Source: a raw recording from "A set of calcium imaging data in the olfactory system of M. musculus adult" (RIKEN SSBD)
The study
Two-photon GCaMP imaging in living adult mice of sensory neuron cell bodies, their axon terminals in olfactory bulb glomeruli, and mitral/tufted (M/T) cells, comparing activity during nasal airflow and during odors at several dilutions.

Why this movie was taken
It is one of many recordings; narrow strips were scanned fast (about 28 Hz) to follow single sniff cycles. Here a tracheotomized mouse received artificial sniffing (one cycle per 0.6 s, inferred) and valeraldehyde 1:100 (inferred from the file label) for 12 s. GCaMP3 (brighter when calcium rises) is in M/T cells, inferred to be dendrites in glomeruli. Both panels show the same 473 x 24 µm strip, 0.66 µm per displayed pixel. Top: fluorescence, lightly smoothed. Bottom: dF/F against the mean of 48-53 s (black no change; red, yellow, white increases; blue, cyan decreases), blurred by 4 µm, detector offset not subtracted. Frames are 0.109 s apart, each the mean of 3 scans, covering 48.0-75.8 s of an 81 s recording. Stimulus times were not recorded; odor is inferred at about 55-67 s from other trials of the series. There is no breathing trace and no motion or bleaching correction. Individual glomeruli are not labelled.

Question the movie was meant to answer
Does M/T cell fluorescence change around the odor exposure, and if so where, when and in which direction?

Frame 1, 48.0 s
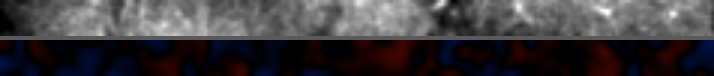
Mitral and tufted cells, the output neurons of the olfactory bulb, each usually send one apical dendrite into a single glomerulus, where its tuft receives glutamate from sensory axons that share one odorant receptor. Local periglomerular and short-axon cells shape that drive with inhibition, so in other bulb recordings an odor excites some glomeruli and suppresses others. GCaMP3 in these cells reports calcium entering through depolarization and spiking, smoothed over a few hundred milliseconds. Here the strip probably crosses several glomeruli: broad patches of dense, mottled labelling look like packed dendritic tufts, and a dark gap, perhaps a vessel or weakly labelled tissue between glomeruli, separates them from a stretch with sparser, brighter spots and short processes.

Because the trachea is cut, a pump sets nasal airflow independently of breathing. Airflow alone can drive sensory neurons mechanically, so the cells may already carry a sniff-locked rhythm before valeraldehyde adds chemical drive.

At 48.0 s the network appears to be in its pre-odor state. Deviations from baseline are weak, mixed in sign and not clearly confined to particular tufts, as expected from noise plus ongoing activity. One frame cannot reveal a sniff rhythm, and resting brightness reflects indicator expression as well as calcium.

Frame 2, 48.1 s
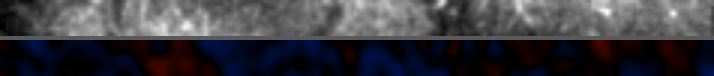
The mitral and tufted cells stay in their pre-odor state, but the tufts beside the dark gap have started to dim together. Across that patch, roughly 60 µm wide, fluorescence slips from about 3% above its baseline to about 3% below. Another dense patch, farther from the gap, stays weakly raised in both frames, and the sparser processes across the gap remain mixed in sign.

A fall of about 6% averaged over so many tufts exceeds the 1-2% frame-to-frame noise expected for a patch that size, so photon noise alone is an unlikely cause. GCaMP3 usually takes several hundred milliseconds to dim after calcium falls, and a partial drop within 0.11 s fits the start of a shared falling phase, perhaps of an airflow-driven rhythm. Slight movement in depth could also produce it. Since one pump cycle lasts about 0.6 s, roughly five or six frames, a real sniff rhythm should make the same tufts rise and fall together at that interval, which two frames cannot test. The weakly raised patch would matter only if it persists or recurs.

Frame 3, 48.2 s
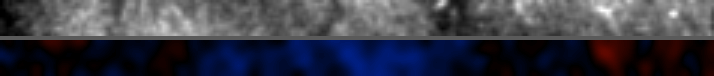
The tufts in the dense region beside the dark gap dip further below baseline, and the dip now spreads into the neighbouring dense stretch, covering very roughly 150 µm. It is still shallow, about 10% at its deepest. Photon noise should not stay coherent over that distance after only 4 µm of blur. Either many tufts share the falling phase of an airflow-driven rhythm, or the tissue has moved slightly in depth. The fine mottling also changes between frames, so movement remains possible. Odor-evoked inhibition is unlikely this far before the inferred odor onset.

The raised patch farther from the gap has mostly faded, so it was not a sustained event. Across the gap, a small raised area beside a bright process strengthens; sharp, bright structures like this are especially sensitive to sideways shifts. If the dip follows the pump, these tufts should recover within a few frames and dip again about 0.6 s later.

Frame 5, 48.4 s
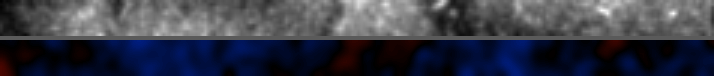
The mitral and tufted tufts beside the dark gap return to baseline or slightly above by 48.4 s, after staying low at 48.3 s. The change takes one frame and fills a patch roughly 60 µm wide, bounded by a dark seam and the gap, a plausible size for one glomerulus. Its tufts would share sensory input and could brighten together as calcium enters with the next airflow-driven excitation. GCaMP3 rises faster than it falls, so an abrupt recovery is plausible.

The next dense stretch stays below baseline, and the dip has also reached the sparser processes across the gap, where the earlier raised area shrinks. Glomeruli may therefore follow the pump with different phases or strengths. The bright process and spot across the gap hardly shift, which argues against large sideways movement, but a small depth change remains possible. The change is weak and has lasted one frame, so it must persist and recur near 0.6 s to support a sniff rhythm.

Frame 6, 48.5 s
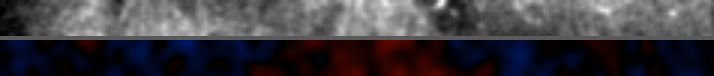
The tufts beside the dark gap stay above baseline for a second frame and rise a little further, so their recovery is not a single-frame flicker. The weak rise now crosses the dark seam into the adjoining dense stretch, making a patchy region very roughly 120 µm wide. This weakens my suggestion that one glomerulus brightened alone: neighbouring glomeruli may be joining with a slight lag, or the seam may lie within one.

Farther along, the dense stretch loses much of its dip but remains mixed, while the sparse processes just across the gap stay mostly low. A shared airflow-driven excitation reaching glomeruli with different strengths or delays could produce this order. Slow depth movement could too, because the fine mottling still changes although the larger structures hold position. If the pump sets the rhythm, the tufts beside the gap should dip again near 48.8-48.9 s. This is still pre-odor fluctuation, not a valeraldehyde response.

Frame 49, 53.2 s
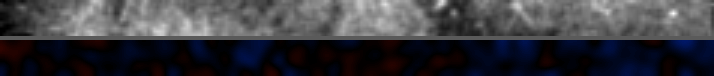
The mitral and tufted cells remain in their pre-odor state, with no lasting shift from 48.5 s but a clear rhythm at the pump's period. Tufts beside the dark gap dip eight times in succession, once every 0.60 s, swinging about 8% either side of their mean. In the cycle ending at 53.2 s they are slightly raised at 52.7-52.8 s, sink at 53.0-53.1 s, then return near baseline. The pump's airflow is the likely pacemaker, through mechanically sensitive sensory axons.

Other stretches share the period at about half that size, each with its own delay. The middle dense stretch lags the gap-side tufts by less than 0.1 s. The dense patch beyond it, still raised near 52.9-53.0 s as they fall, and tissue across the gap lag by roughly 0.1-0.15 s. Separate receptor inputs and local inhibition could give glomeruli such phases. The strongest rhythm stops near the seam and the gap, 60-70 µm apart, a plausible single glomerulus.

Sideways motion locked to the pump is below 0.1 µm, so it explains little of this; a pump-linked depth change is harder to exclude. Any valeraldehyde response must outlast or exceed this fluctuation.

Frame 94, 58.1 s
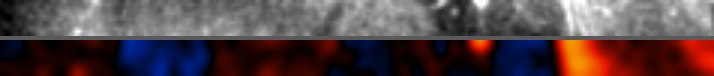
Mitral and tufted cells enter a new, glomerulus-specific state at about 55.0 s, which fits valeraldehyde arriving within one pump cycle. Across the gap, a band of fine processes, probably dendrites of a strongly driven glomerulus, brightens by about 40% within 0.3 s, reaches about 65% near 56.5 s and still holds about 50% at 58.1 s. A spot nearer the gap and the strip's end rise with it. The middle dense stretch also jumps at once, by more than 25% at its peaks, but by 58 s it returns to baseline between sniffs. The dim stretch at the opposite end gains only about 13% and fades within 3 s. Sniff-paced drive therefore rides on sustained excitation that declines at a different rate in each glomerulus. Neighbouring bright spots hold position, so movement alone cannot explain this.

A strip beside the excited band stays about 6% low from the first odor cycles, and a dense patch about 60 µm wide sinks more slowly, to 9-10% below baseline by 57.5-58 s. Their sniff ripple shrinks to about half or less while the gap-side tufts keep cycling, so they seem to lose airflow drive itself. Local inhibition could do this. So could reduced glutamate release from their sensory axons, which accompanied nearly all M/T suppression in another study (PMC8059884).

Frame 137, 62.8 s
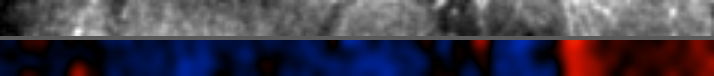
The mitral and tufted cells keep the same glomerulus-specific pattern, but the excitation has weakened, as expected if valeraldehyde is still present and the drive is adapting. Calcium in the band of fine processes stays above baseline through the whole cycle, yet its sniff peak at 62.3-62.4 s is about 36%, against about 59% near 57.7 s. The spot near the gap is also weaker. In other recordings, reduced glomerular responses after a 30 s odor arose mainly in the sensory neurons (PMC4585128). Bleaching is a minor factor, because the dim stretch at the other end holds its baseline.

The sparse stretch beyond the band hovers near baseline by 62 s before a weak rise at 62.8 s, but on the way it flares once, to about 20% at 60.5-60.8 s, and falls back within half a second. The flare is not repeated on the next sniff, so it is probably a spontaneous burst on top of the odor drive.

The 60 µm patch and the strip beside the band remain below baseline, so their suppression lasts many cycles. The middle stretch still rises at 62.3-62.4 s and fades, while the gap-side tufts sink deepest at 62.7 s, eight pump cycles after 57.9 s. Airflow pacing persists beneath the odor response.

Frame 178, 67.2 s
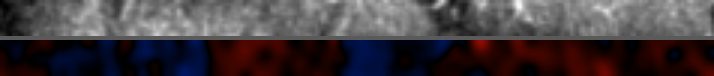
Mitral and tufted cells are leaving the odor state, which fits valeraldehyde drive ending near 67 s. In the band of fine processes, calcium makes a last sniff peak near 66.6 s, then falls to about 6-7% above baseline by 67.1-67.2 s with hardly a trace of the next sniff-paced rise. The fall has a time constant near 0.4 s, as expected for GCaMP3 decay after input stops. That last peak, about 28%, is lower than the 36% reached at 62.3-62.4 s, so the band was still adapting, though more slowly than at first.

The suppressed strip beside the band stays low until 67.0 s, then rises to about 5% above baseline at 67.2 s, and a process there brightens in place. Its suppression therefore ends as its neighbour's drive ends. Inhibition lifting would do this, but so would recovery of its own sensory input once the odor leaves. The 60 µm dense patch recovers more slowly and remains partly low.

The middle stretch still falls and recovers within the cycle, and the gap-side tufts dip deepest at 66.9 s, seven pump cycles after 62.7 s. Airflow pacing thus continues as the odor drive ends.

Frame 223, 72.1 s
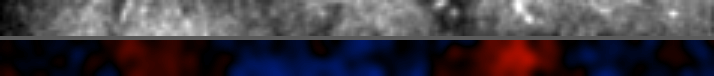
The mitral and tufted cells do not simply return to their pre-odor state: once the inferred valeraldehyde drive ends, the tufts it suppressed swing above their old baseline. The dense 60 µm patch crosses baseline by about 67.7 s, peaks near 12% around 69 s and is almost back by 71 s, with only small sniff peaks at 72.1 s. The strip beside the former excited band, now within a raised patch roughly 55 µm wide, overshoots for longer, reaching about 14% at sniff peaks from 68.4 s and 15% at 72.1 s. Both regain their sniff ripple, so airflow drives them again.

Release from inhibition with rebound firing, or an overshoot in sensory input, could explain this. The rebound stays inside the borders of the suppressed patches and recurs there in three repeat trials, so chance movement is unlikely, although some depth change cannot be excluded. Bleaching cannot produce these rises.

The formerly excited band settles about 3% below baseline. The middle stretch still rises once per cycle, but on a mean 3-6% lower than before odor; weaker airflow drive, lingering inhibition or slow drift could explain that. The gap-side tufts keep dipping every 0.6 s, most recently at 71.7 s, eight pump cycles after 66.9 s.

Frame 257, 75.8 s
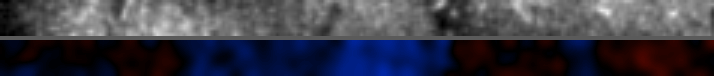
The mitral and tufted cells have largely settled toward pre-odor activity, with weak, cycling calcium signals replacing the strong excitation of the odor period. Across the gap, the 55 µm patch around the once suppressed strip still averages about 6-8% above baseline through about 74 s and rides a full sniff ripple. In the last cycle it swings between about 1% and 7%, and its bright process is fainter, so its rebound fades over many cycles. The 60 µm dense patch cycles around its baseline, so its own rebound is over.

The gap-side tufts are deeply low at 75.3 s, slightly raised by 75.5 s and low again at 75.8 s, keeping the pump rhythm they had before odor. The 60 µm patch and the 55 µm patch still peak roughly 0.1-0.2 s later in each cycle. These fixed delays suit separate glomerular inputs, although a pump-linked depth change is not excluded.

The middle stretch briefly nears baseline at 75.6 s, so it is not silenced, but its cycle still runs slightly lower than before odor; weaker drive or slow drift could explain this. Tissue farthest beyond the gap rises by about 5% from 75.5 s and stays up as the gap-side tufts fall, without a clear sniff rhythm of its own.

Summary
Mitral and tufted cells receive odor drive through apical tufts, each usually confined to one glomerulus, while local interneurons add inhibition. From 48 to 55 s, the tufts showed only weak calcium fluctuations, largest beside the dark gap, repeating every 0.60 s. Airflow probably paced them, with delays up to about 0.15 s between stretches. At about 55.0 s, a band of fine processes across the gap brightened by 40% within 0.3 s. It peaked near 65% at 56-57 s, then declined toward 24%, with sniff-paced ripples throughout. The middle stretch was also excited but lost most of its gain, and the dim far end responded for only about 3 s. A strip beside the band fell below baseline at once and a 60 µm dense patch over about 2.5 s; both lost most of their sniff ripple. Excitation collapsed between about 66.7 and 67.5 s, close to GCaMP3 decay after drive stops. The suppressed tufts then rebounded above baseline, the 60 µm patch until about 71 s and the strip still weakly at 75.8 s.

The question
Yes, M/T fluorescence changes strongly around the inferred odor period. The rise near 55.0 s, the sustained change for about 12 s and the fall near 67 s match the odor's duration. Direction depends on place: the band, nearby spots and middle stretch increase, the 60 µm patch and adjoining strip decrease, and gap-side tufts mainly keep cycling. Three repeat trials show nearly the same map of increases, decreases and rebounds. Valeraldehyde as cause remains inferred without a stimulus record or blank trial, because all four trials carry the same odor. The decreases are only 6-9%, but they recur within fixed borders and sideways movement is too small to explain them; depth change is not measured.

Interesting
First, suppressed tufts lose their airflow ripple during odor and overshoot afterward. Lateral inhibition is one explanation, but adjacency to a strongly driven glomerulus is weak evidence: inhibitory partners can lie up to 1 mm away without spatial order (PMC6367436), and M/T suppression was usually accompanied by reduced glutamate input (PMC8059884). I am confident in the loss and rebound, not in the mechanism. Imaging glutamate release or sensory terminals in the same glomeruli, with local GABA receptor block, would separate these.

Second, while the band's mean excitation falls by about half, its sniff-paced ripple shrinks less, from roughly 10% to 6%. Tonic drive may adapt more than phasic drive; repeat trials lean the same way. My confidence is moderate, because slow GCaMP3 blurs the ripple. Simultaneous imaging of sensory terminals and changes in pump rate would separate input adaptation from bulb circuitry.

Third, after odor the middle stretch cycles 3-5% below its old baseline in this trial, and lower in the repeats too. This could be after-inhibition or reduced airflow drive. My confidence is low, because drift or bleaching could contribute, although the dim far end nearly keeps its baseline. Blank trials, longer recordings and a calcium-insensitive reference label would decide.

